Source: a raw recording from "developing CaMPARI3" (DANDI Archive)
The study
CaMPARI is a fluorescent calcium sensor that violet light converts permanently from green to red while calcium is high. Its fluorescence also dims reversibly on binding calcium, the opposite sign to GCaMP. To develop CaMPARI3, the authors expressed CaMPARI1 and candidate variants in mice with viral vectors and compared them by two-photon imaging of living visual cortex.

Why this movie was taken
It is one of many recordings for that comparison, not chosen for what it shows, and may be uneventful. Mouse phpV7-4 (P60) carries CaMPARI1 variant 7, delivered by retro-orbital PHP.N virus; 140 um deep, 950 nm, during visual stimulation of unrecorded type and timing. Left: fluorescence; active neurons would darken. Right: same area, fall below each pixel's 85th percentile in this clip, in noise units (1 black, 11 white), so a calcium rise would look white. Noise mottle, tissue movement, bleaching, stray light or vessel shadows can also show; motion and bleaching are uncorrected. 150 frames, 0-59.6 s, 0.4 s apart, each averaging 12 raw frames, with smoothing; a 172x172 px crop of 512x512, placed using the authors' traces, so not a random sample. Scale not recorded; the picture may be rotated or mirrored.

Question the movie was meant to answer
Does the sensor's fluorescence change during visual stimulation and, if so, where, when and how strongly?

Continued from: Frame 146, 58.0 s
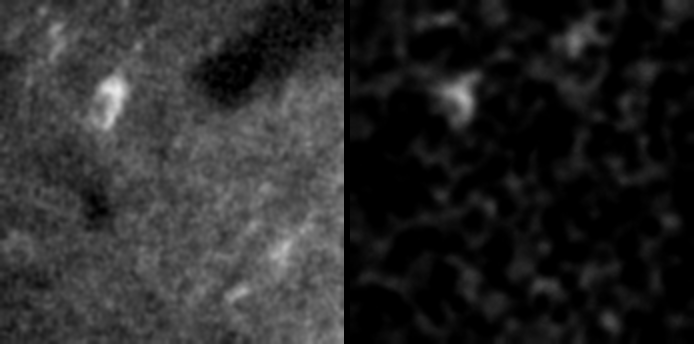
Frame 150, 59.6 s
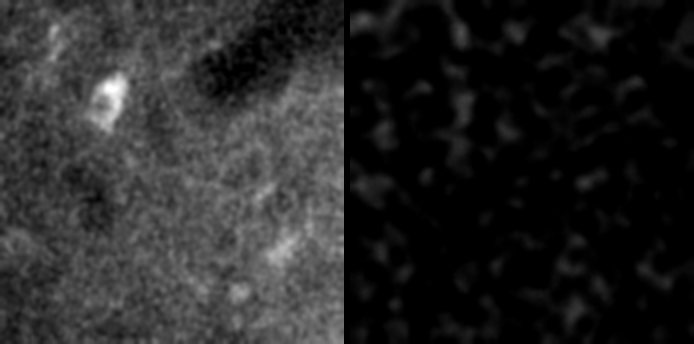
The strongly expressing cell regains most of its brightness, so its second dip, like the first, is reversible. Its fall patch shrinks quickly from 58.0 to 58.8 s; by 59.6 s only a faint broken chain remains, extending above and below the cell. From its low at 56.8 s the cell takes about a second and a half to recover half its loss, a little faster than after the first dip. Pumps and exchangers clearing calcium could produce this time course, and so could tissue settling.

The chain beyond the soma fits movement or noise better than cytoplasmic calcium. In the last frame the small sensor-free patch looks diffuse and the cell's rim uneven, but that frame is noisier than the others, so this is weak evidence of movement.

At the end of the clip the tissue is within about 1% and the cell within about 3% of their brightest, so bleaching is slight. Only this cell dimmed strongly, twice, to the same depth and each time lagging a tissue-wide dimming. Its fixed outline makes calcium the better-supported cause, with some movement alongside, but without stimulus timing neither dip can be tied to vision.

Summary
Neurons in upper visual cortex carry a calcium sensor here. Spiking admits calcium, calmodulin binds it and its partner peptide, and the fluorophore dims until pumps and exchangers clear the calcium. One strongly expressing neuron shows a bright rim around a dim centre, probably cytoplasm around a sensor-poor nucleus; most other bodies are faint.

For about 22 s no cell shows a convincing rise, though the whole tissue dims by nearly 4% near 11 s and recovers, the bright neuron roughly in proportion. The tissue dims again from 21.6 s, by about 5%. The bright neuron then falls much further, to about 30% below its normal signal above the surrounding tissue at 23.6 s, and is half recovered by 26.4 s. The neuropil recovers alongside it, only slightly earlier. From 29 to 53 s only weak scatter appears. Tissue-wide dimming returns from 54.0 s, reaching about 6% at 55 s, and the same neuron again falls about 30%, lowest at 56.8 s and largely recovered by 59.6 s. The tissue does not visibly shift during either dip. Bleaching is slight.

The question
Partly. The sensor's fluorescence does change: one neuron dims reversibly twice, at about 22-27 s and 54.5-59 s, each time by about 30% above its surroundings, and no other visible cell dims comparably. Shared falls of about 4-6% spread across the tissue near 11, 23 and 55 s. At both lows the neuron loses a similar fraction around its rim and keeps its outline, and it falls more than twice as far as a shared loss would predict; this fits a calcium rise better than movement. Movement is not excluded: a thin process sharpens during parts of both dips, though not when the cell is dimmest in the second, and the cell is briefly displaced near 25.2 s. Stimulus timing is unknown, so neither dip can be tied to vision. The size of the fall is not a calcium concentration, and sparse spiking could be missed.

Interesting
1. The bright neuron's strong dips lagged tissue-wide dimming, by about half a second the first time and well over a second the second, but the 11 s episode brought only a proportional fall. A common trigger, such as visual input or arousal, might engage the whole neuropil and sometimes this cell. In other mice running raises many visual cortex responses (PMC5030095). Confidence: high for the sequence, low for the trigger. Test: record stimulus times, locomotion and pupil with a calcium-insensitive second-colour marker.

2. Tissue-wide dimming took a similar fraction from bright and dim places and left texture in place, so a shift in depth is not its best explanation. Neuropil calcium or extra light-absorbing blood could do it; gratings dim calcium-insensitive GFP in mouse visual cortex, where GFP changes follow vessel dilation (PMC12119086). Confidence: high that it is shared, low for the cause; its recurrence is irregular, with no 11 s rhythm. Test: the same marker, plus vessel diameter.

3. The crescent-shaped dip at 57.2 s follows the thickest, brightest cytoplasm, as a uniform fractional loss predicts, so it need not mean one-sided calcium or displacement. The dips' recovery over seconds is compatible with slow calcium release by purified CaMPARI1, about 0.3 per second (PMC6202339), though variant 7 may differ. Confidence: high for the shape, moderate for calcium. Test: fast volumetric imaging during electrically evoked spikes.

